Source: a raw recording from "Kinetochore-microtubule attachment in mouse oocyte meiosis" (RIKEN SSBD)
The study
The authors ask how the stability of kinetochore-microtubule attachments is regulated in space and time during meiosis I in mouse oocytes, looking at Aurora B/C kinase, PP2A-B56 phosphatase, Cdk1 and BubR1.

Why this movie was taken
It is one of a set of oocytes expressing mEGFP-BubR1, either wild type or a mutant ("3A" in the archive). Which form this oocyte had is not recorded; "BubR1-CAD" in the file name is not explained. Left: confocal fluorescence, maximum projection of 17 planes 1.5 µm apart; green is mEGFP-BubR1, magenta is H2B-mCherry (chromosomes). Right: transmitted light, middle plane only. Field 30 µm, 0.068 µm per pixel. 65 frames about 15 min apart, 0 to 958.5 min; time zero is the first frame, whose stage is not recorded. 14 frames are missing and black. Images are smoothed, gamma 0.8, with fixed contrast per channel, so a weak channel may be mostly background; bleaching is uncorrected. The projection hides depth, and whole-field jumps are probably the microscope re-centring. No treatment is stated.

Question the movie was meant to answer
Where is this form of BubR1 over time, and what do the chromosomes do in an oocyte expressing it?

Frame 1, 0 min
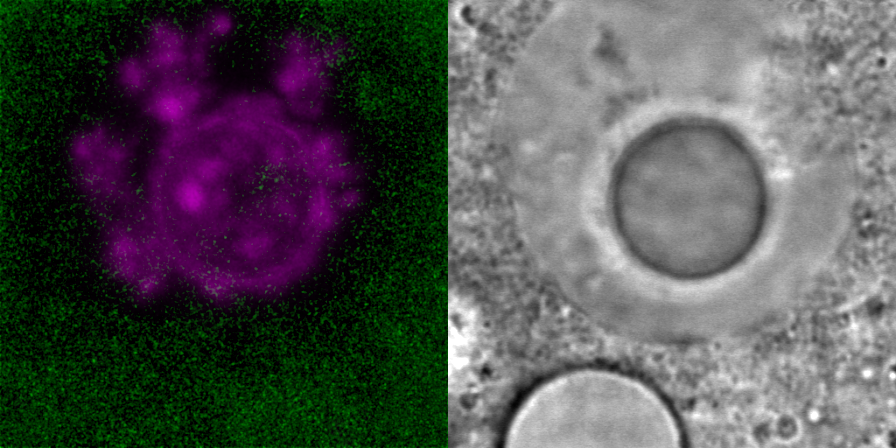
This is a fully grown mouse oocyte still held in prophase of meiosis I, with its nucleus, the germinal vesicle, intact: transmitted light shows smooth nucleoplasm bounded from granular cytoplasm, around one large round nucleolus. H2B-mCherry marks chromatin as a rim around that nucleolus plus diffuse clumps reaching into the nucleoplasm. This resembles the surrounded-nucleolus state, which in other work goes with transcriptional silencing and competence to mature. The smooth sphere in the cytoplasm is probably an oil droplet left by microinjection.

When Cdk1 activates, the envelope normally breaks down, the chromosomes condense as bivalents, and a spindle assembles without centrosomes. Kinetochores must then exchange early, error-prone attachments for stable ones. Aurora B/C phosphorylation destabilizes attachments, while PP2A-B56, recruited by BubR1, counters it; BubR1 also serves the spindle checkpoint, which restrains anaphase. The movie asks where this BubR1, wild type or 3A, goes, and whether the chromosomes align and separate.

For now, mEGFP-BubR1 is weak and spread through the cytoplasm, with much less signal in the nucleus, so the envelope probably still keeps it from the chromosomes. No kinetochore foci are visible, as expected before breakdown, although the faint, noisy signal could hide small pools.

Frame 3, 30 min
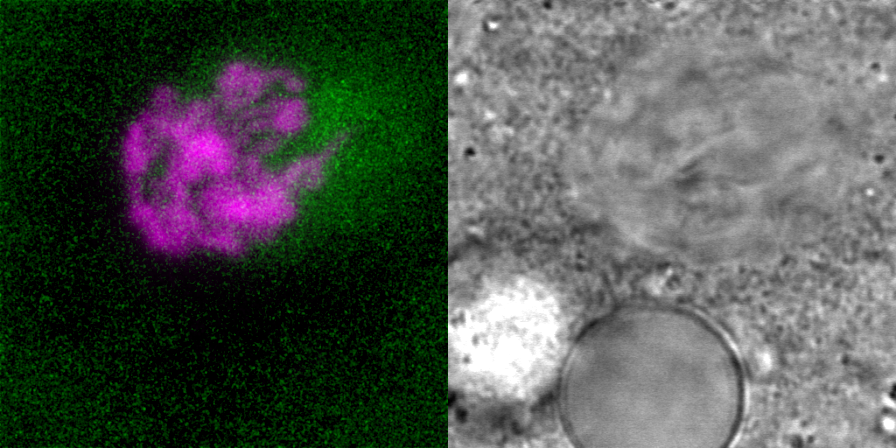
The oocyte has resumed meiosis: its germinal vesicle broke down between 15 and 30 min. At 15 min the nuclear border and nucleolus still stood; by 30 min both have gone, leaving a smaller, streaky, organelle-poor zone. Cdk1 activation probably drove this, dismantling the lamina and nucleolus. The chromatin has lost its ring and drawn into a compact, lumpy mass, and H2B-mCherry is brighter as DNA packs more tightly, although individual bivalents are not yet resolved.

mEGFP-BubR1 now forms a diffuse cloud along one side of the chromosomes, which began as a faint patch beside the nucleus at 15 min. A tapered chromatin arm points into it, also hinted at 15 min, so microtubules and motors at an organizing centre may be pulling there; no tubulin marker tests this. Faint BubR1 signal also overlaps the chromosomes, consistent with the barrier being lost, but the projection could stack separate layers, and discrete kinetochore foci are not evident.

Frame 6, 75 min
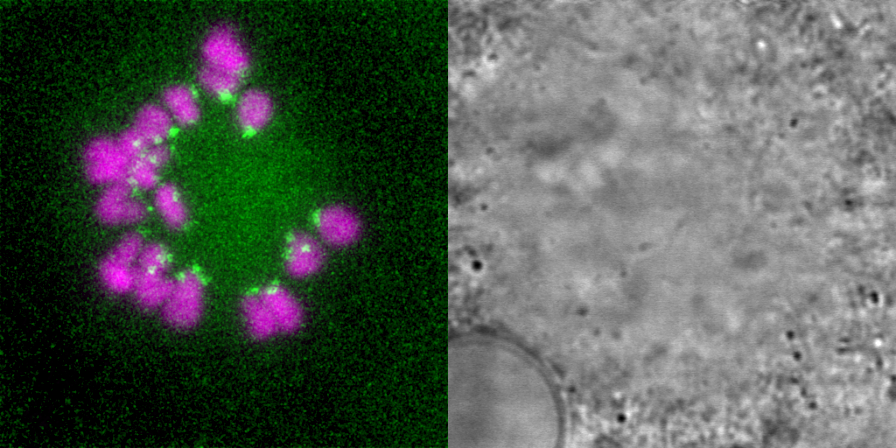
The oocyte has entered prometaphase: its chromosomes have individualized into compact bivalents and spread into an open ring around a chromosome-free centre. At 45 min they were still a ragged, clumped mass, so most of the spreading came between 45 and 75 min. In other work on mouse oocytes, a microtubule ball forms first and bivalents are pushed to its surface, then arranged into a prometaphase belt. The ring fits that, and mEGFP-BubR1's diffuse cloud, formerly beside the chromosomes, now fills its centre, probably the forming spindle. The projection cannot tell a belt from a shell, and tubulin is unmarked.

BubR1 foci, first clear at 45 min, are brighter now and mostly face inward, with chromosome arms outward. These are presumably kinetochores, probably contacting microtubules mainly laterally or unstably, since strong BubR1 in other cells marks immature attachments. This form can therefore reach kinetochores, but its phosphatase recruitment remains untested.

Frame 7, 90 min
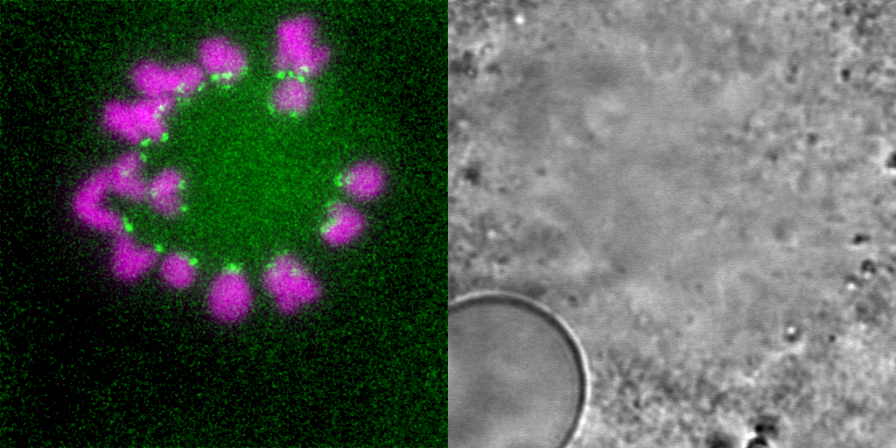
The oocyte remains in prometaphase, and its bivalents are spreading more evenly around the probable spindle mass. The crowded cluster along one side at 75 min has loosened into more separate bivalents, and the ring has widened from about 18 to 21 µm along one axis with little change along the other. A growing microtubule ball, with motors pushing chromosome arms outward, would explain this. mEGFP-BubR1's diffuse signal now fills the wider interior more evenly, though a gap persists on one side.

BubR1 foci still line the inner edge while most arms point outward, so the presumed kinetochores probably face the microtubules. Several bivalents carry more than one focus along that edge, and a strongly bent chromatin mass, either one bivalent or two overlapping, opens inward. Such arrangements suggest lateral contacts rather than settled biorientation, but a ring seen end-on could hide kinetochore pairs stretched in depth. The persistent foci fit immature attachments; they do not reveal whether PP2A-B56 is being recruited.

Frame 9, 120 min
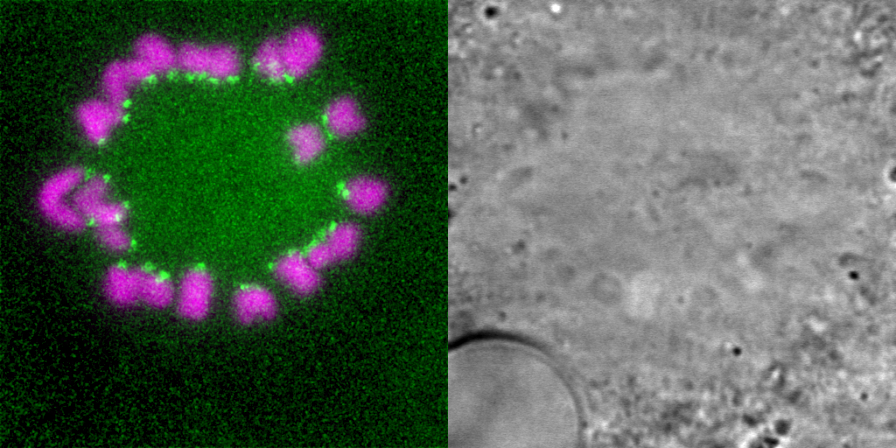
The oocyte is still in prometaphase, and its bivalents have spread into a more open, evenly occupied ring as the probable microtubule mass grows. The ring has lengthened from about 21 to 23.5 µm along one axis while staying near 20 µm along the other, and diffuse mEGFP-BubR1 fills the enlarged interior. This could be early elongation of the spindle, or a belt widening as seen end-on; without tubulin or depth, neither is established.

Several bivalents now lie along the ring with BubR1 foci spaced in a row on their inner edge. The strongly bent mass persists, with a focus near each tip, which favours a single bivalent folded outward at its chiasma. Mouse chromosomes are telocentric, so its presumed kinetochores would sit at those tips, facing the microtubules. The foci have not clearly weakened, so attachments are probably still largely lateral or unstable.

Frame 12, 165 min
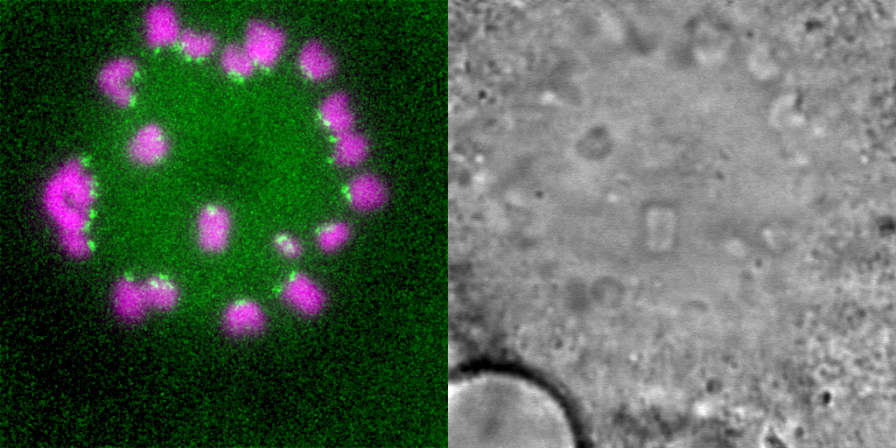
The oocyte remains in prometaphase, but some bivalents may be starting to leave the ring for its interior, as expected when a prometaphase belt fills in toward a plate. At 135 min the centre was empty; now two larger bivalents and one small one overlie it. An upright bivalent on the ring at 135 min is probably the one now about 4-5 µm further in. Transmitted light outlines both larger ones near its middle plane, favouring true inward movement over projection from above or below, though its focus is deep. Another bivalent overlapped the interior at 120 min but was back at the edge by 135 min, so such moves may be reversible.

The ring has become rounder, about 23 µm both ways, which weakens my suggestion of early spindle elongation. BubR1 persists at presumed kinetochores, including both tips of a clearly folded bivalent facing inward. Most attachments are thus probably still immature, and no plate has formed.

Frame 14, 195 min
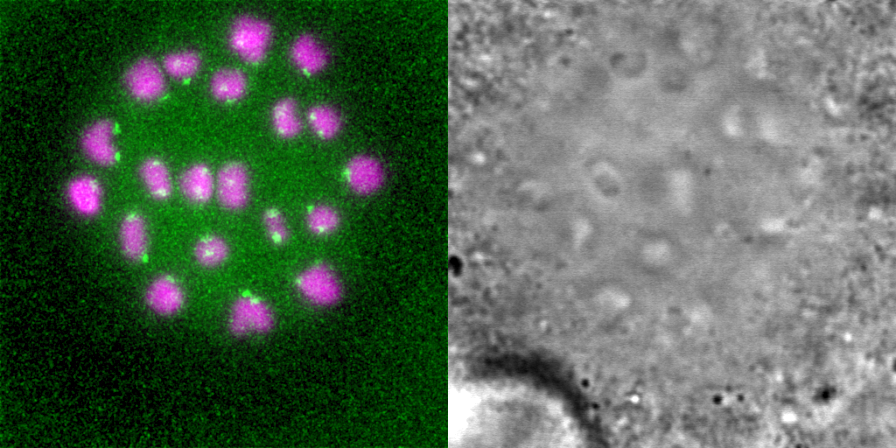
The oocyte is still in prometaphase, but its bivalents are redistributing from the edge of the probable spindle mass into the interior, which strengthens the case for inward movement. The crowded edge cluster broke apart by 180 min. One bivalent apparently from it then joined two interior ones, forming a short row by 195 min, while another moved in from elsewhere on the rim. Transmitted light outlines several inner bivalents near its middle plane. H2B now resolves about 20 bodies, matching the mouse bivalent number, with no sign of premature separation.

Several inner bivalents, including the smallest, carry mEGFP-BubR1 foci near opposite ends, roughly along a shared axis. Opposing microtubule pulls may be starting to biorient them, although projected end positions do not prove attachment. Rim bivalents, including the folded one, still point both tips inward. The overall array remains round, about 22 µm across, so bipolar elongation and a full plate are not evident. Persistent BubR1 foci suggest attachments are still maturing.

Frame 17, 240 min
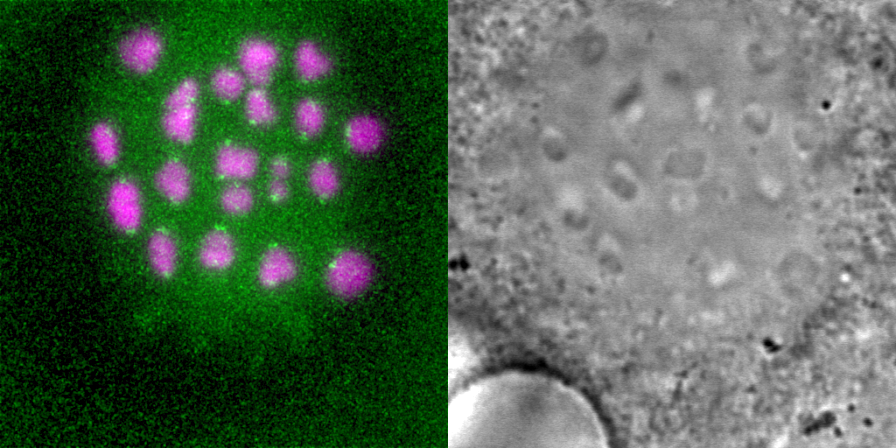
The probable spindle now seems to be becoming bipolar, and many bivalents are turning to share its axis. Diffuse mEGFP-BubR1 begins to reach past the chromosomes by 225 min and extends roughly 3-4 µm beyond the lowest row by 240 min. Meanwhile the chromosome array has shortened along that direction, from about 21 to 18 µm, as expected if a microtubule ball lengthens while bivalents gather toward its middle. No plate has formed, and the far side runs to the field edge, so two poles are not yet shown.

Many bivalents now carry BubR1 foci at ends facing along this axis. The smallest has stretched from about 2.4 to 3.1 µm into two lobes with foci at its outer ends, probably pulled by opposing microtubules while still linked. The inward-facing pairs at the rim have largely gone, though outlying bivalents remain. Many foci are dimmer while the diffuse signal persists, consistent with maturing attachments rather than bleaching alone.

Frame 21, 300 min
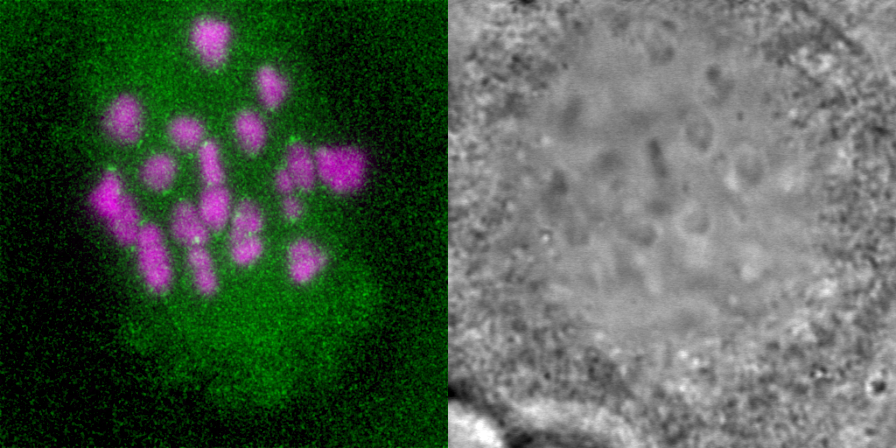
The probable spindle is elongating, and bivalents appear to be coming under tension along its axis. Diffuse mEGFP-BubR1 now reaches about 7 µm past the lowest bivalents, up from 3-4 µm. It also extends beyond most chromosomes on the opposite side, which strengthens the case for bipolarity. Its near end is broad and lobed, as acentrosomal poles can be while organizing centres are still sorting, but neither pole is marked.

One outer bivalent, if tracked correctly, lengthens from about 3.4 to 5 µm along the axis. The smallest stretches to about 3.9 µm at 285 min, then shortens slightly. Its lobes look nearly separate but stay paired, so opposing pulls on linked homologues are likelier than early separation.

Congression is uneven: the array narrows to about 15.5 µm along the axis by 270 min, then returns to almost 19 µm as one bivalent is left far toward the other pole. BubR1 foci have mostly dimmed by 300 min, but some bright ones remain, so attachment maturation is probably incomplete.

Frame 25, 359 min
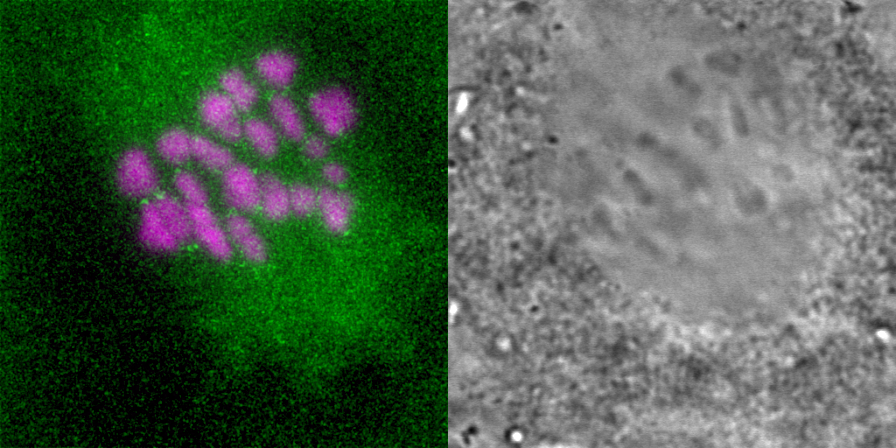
The bivalents are now congressing and mostly aligning with the probable spindle axis, moving the oocyte into late prometaphase. The lagging bivalent near the far pole rejoins the others between 329 and 344 min, and by 359 min the array is an oblique band about 13 µm deep along the axis, down from almost 19 µm. It is still several bivalents thick, so no tight metaphase plate has formed. Diffuse mEGFP-BubR1 lies broadly on both sides of the band, further supporting bipolarity. The axis has tilted by roughly 30°, either because the spindle turned or because the whole oocyte rolled.

BubR1 foci are now sparse and faint, except for a few near an edge cluster, while the diffuse signal persists. Kinetochores are therefore probably shedding BubR1 as attachments mature under tension. The smallest bivalent's lobes drew in to about 1.4-1.6 µm apart at 315-329 min and now sit about 2 µm apart along the axis with a visible gap, no wider than at 285 min. Lobes that spread, recoil and spread again are probably still tethered by a thin chiasma under opposing pulls, so early homologue separation is less likely, though overlap with a neighbour hides one lobe at 344 min.

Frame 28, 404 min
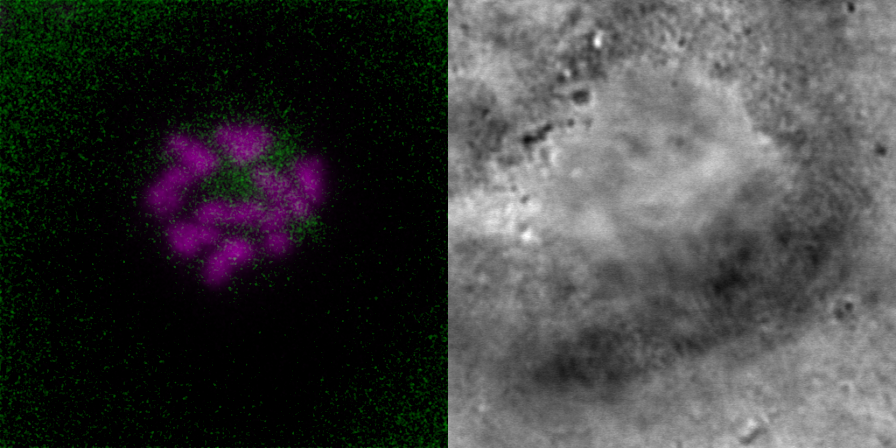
The oocyte has entered anaphase I, with homologues separating between 374 and 389 min. At 374 min the bivalents still formed a thick band about 14 µm deep between two diffuse mEGFP-BubR1 regions, a few presumed kinetochores still carried BubR1, and the smallest bivalent's lobes were still paired about 2 µm apart. By 389 min H2B marks close to 40 smaller bodies, about the number of dyads expected from 20 separated bivalents, and they have spread to about 22 µm along the former spindle axis while becoming no wider across it. APC/C activation and separase cleavage of arm cohesin would explain such abrupt release. The BubR1 foci vanish in the same step while the diffuse pool stays bright, so kinetochores have probably lost BubR1 as anaphase begins. The bodies still trail along the axis rather than forming two clean sets; early anaphase or an oblique spindle would do this, and accuracy is unresolved.

By 404 min one chromosome group has crowded into a ring about 12 µm across, probably one segregated set seen near end-on. Faint chromatin at the field edge, about 17 µm away and in line with the former axis, is probably the other set. BubR1 has faded to a weak patch within the ring, but H2B is dimmer too, so depth or an overlying droplet contributes. No polar body is clearly visible.

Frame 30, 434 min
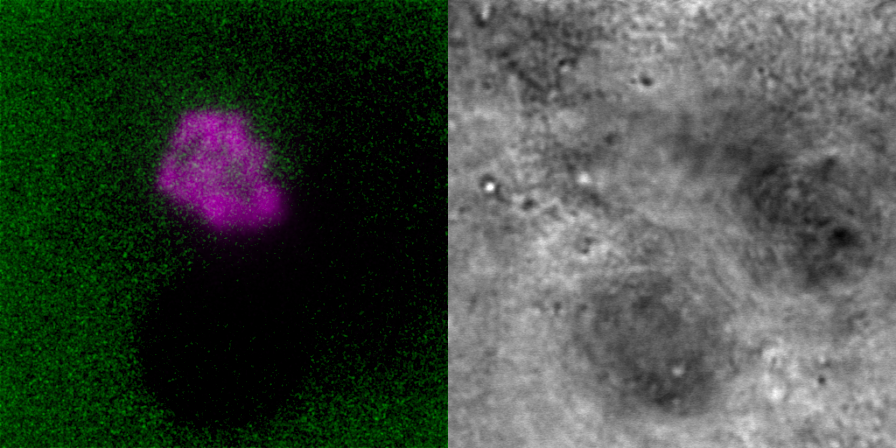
The chromosome group in view has clumped into one mass, as expected when segregated chromosomes gather at the end of anaphase I. Its 12 µm ring closes to about 9 µm by 419 min with one body still projecting, and by 434 min H2B-mCherry marks a lumpy, nearly continuous mass. Loss of spindle pull and a partial fall in Cdk1 activity would favour such crowding; mouse oocytes normally pass to meiosis II without rebuilding a nucleus, and none is evident here. The faint partner glimpsed at the field edge at 404 min is now out of view, so this is probably one set after segregation, which could belong to oocyte or polar body.

Kinetochore BubR1 foci are not discernible, and only a faint diffuse pool overlaps the chromatin. The cytoplasmic signal is stronger again on one side, so its loss at 404 min was probably partly position or depth. Two round bodies lie beside the chromosomes in transmitted light, probably the droplets that sat near the nucleus at the start; BubR1 is excluded around the nearer one, making a droplet likelier than a polar body.

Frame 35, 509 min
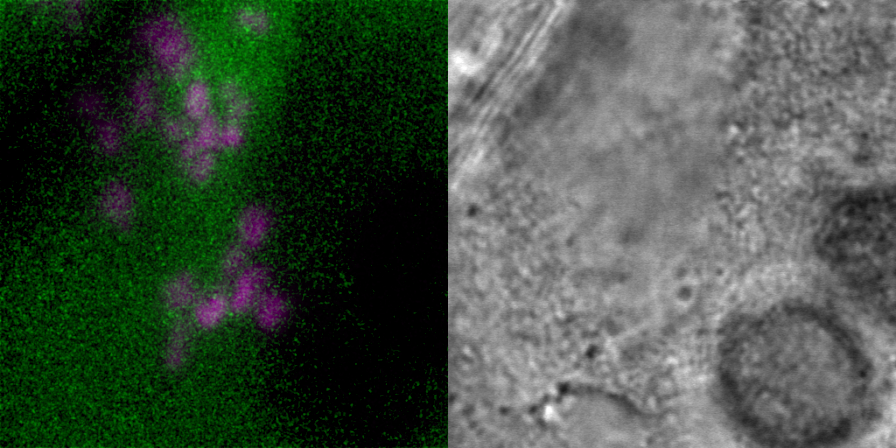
The oocyte has entered meiosis II, and its remaining chromosomes are spreading out on what is probably a new spindle. By 479 min the clump has loosened into an irregular group with mEGFP-BubR1 foci and a diffuse cloud beside it. Renewed foci suggest Cdk1 activity has recovered and kinetochores are again unattached or weakly attached. A second, compact chromatin mass lies just beyond a boundary at the oocyte's edge, probably in the first polar body. This fits the two sets separated along the axis in anaphase I; the group near the droplets is then the oocyte's own.

By 509 min roughly 20 bodies straggle over about 24 µm in two loose clusters, along a smooth, organelle-poor zone with diffuse BubR1, probably the spindle. They form no plate, so congression is poor; early sister separation cannot be excluded because dyads and single chromatids are not resolved. Foci are not discernible, but chromosomes are dim and blurred, so depth may hide them.

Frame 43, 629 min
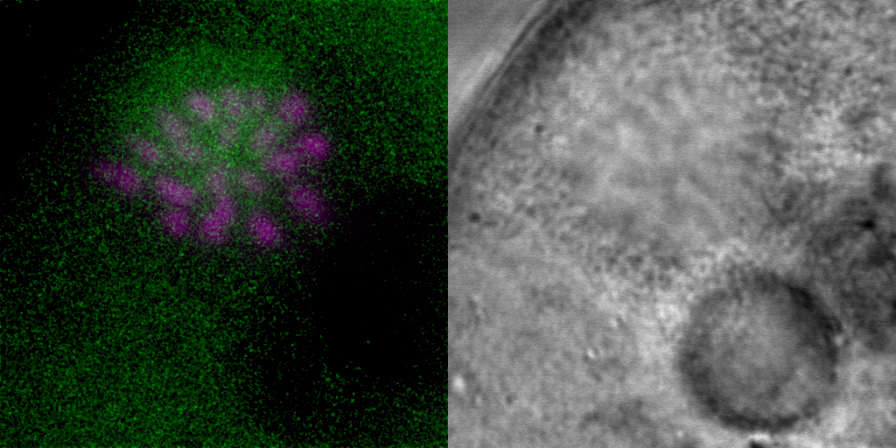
The oocyte is gathering its meiosis II chromosomes onto the new spindle, so the poor congression I noted at 509 min was a passing stage. The two straggling clusters have become one elongated, open ring by 524 min, and by 569 min a rounded group about 12 µm across, with one outlier 4-5 µm away that reaches its edge by 614 min. The group then changes little, about 15 by 11 µm including that chromosome at 629 min. It may be a forming metaphase II plate seen obliquely, although a prometaphase shell would project similarly.

H2B resolves about 20 bodies, the number expected for intact dyads, so widespread sister separation now looks less likely; overlap could still hide an error.

Diffuse mEGFP-BubR1 fills the group and extends a few micrometres beyond one side within an organelle-poor zone near the cortex, probably marking the spindle. Kinetochore foci remain indiscernible, consistent with maturing attachments, but dim signal could conceal weak ones.

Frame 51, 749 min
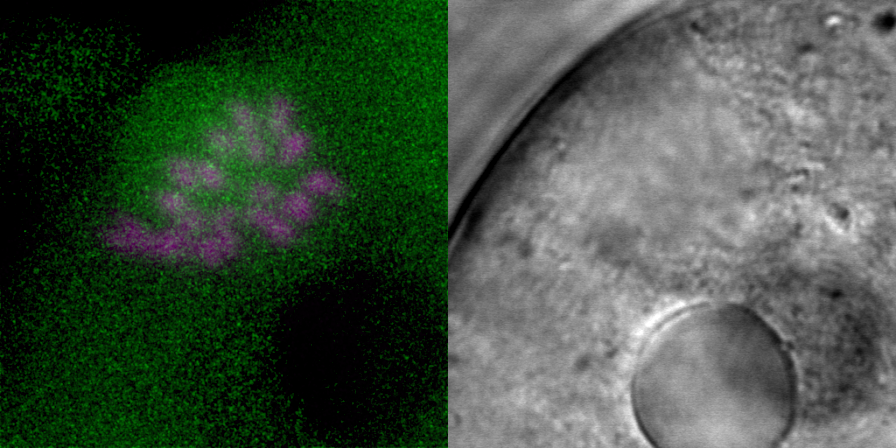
The oocyte is holding its meiosis II chromosomes together on the probable spindle without entering anaphase. This fits approach to metaphase II arrest, where Emi2 normally restrains APC/C until fertilization, although the cause is not tested here. The rounded group becomes a slanting band by 674 min, and the former outlier joins a row along one side by 689 min. At 749 min the group still spans about 15-16 µm, but two uneven rows flank a sparse centre rather than forming a tight plate. Incomplete congression or a tilted plate could produce this pattern; the droplet's sharper outline suggests the oocyte has shifted or rolled.

Diffuse mEGFP-BubR1 forms a dome reaching about 5 µm beyond the chromosomes toward the cortex, roughly where the cytoplasm lacks organelles, probably marking one spindle half. The opposite half is not distinct. Kinetochore foci remain undetectable, so the chromosomes show no clear renewed BubR1 recruitment, though dim signal and overlap could hide weak foci or separated chromatids.

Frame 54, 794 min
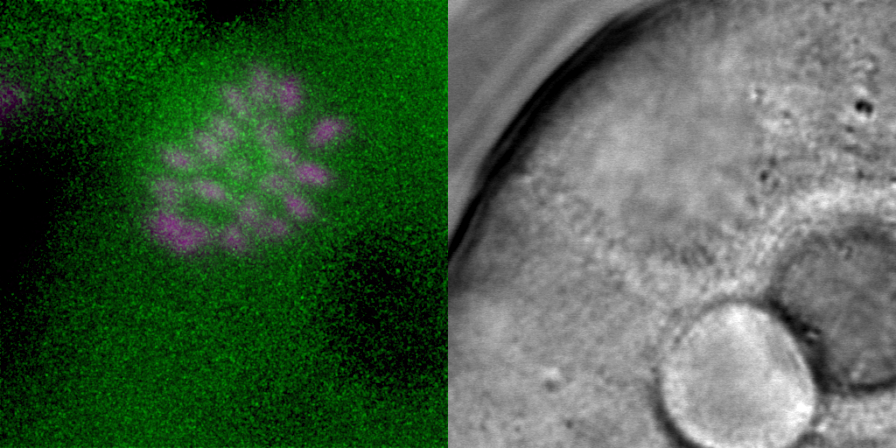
The oocyte is still holding its meiosis II chromosomes together, with no sign of anaphase. The two rows flanking a sparse centre at 749 min do not move apart. By 764 min they have merged into a rounded field of about 20 bodies, which stays about 13 µm across through 794 min. This argues against segregation into two sets and is compatible with intact dyads, though paired chromatids are not resolved. Much of the change is probably the oocyte rolling, because the droplets' outlines alter at the same step; a plate seen nearly face-on, or a prometaphase shell, would project this way.

mEGFP-BubR1's dome beyond the chromosomes has become shallower, and its diffuse signal now overlaps and surrounds them, as expected if the spindle is viewed more along its axis. No kinetochore foci are discernible. A compact chromatin mass reappears beyond the oocyte's edge, probably in the first polar body, further supporting completed segregation in meiosis I.

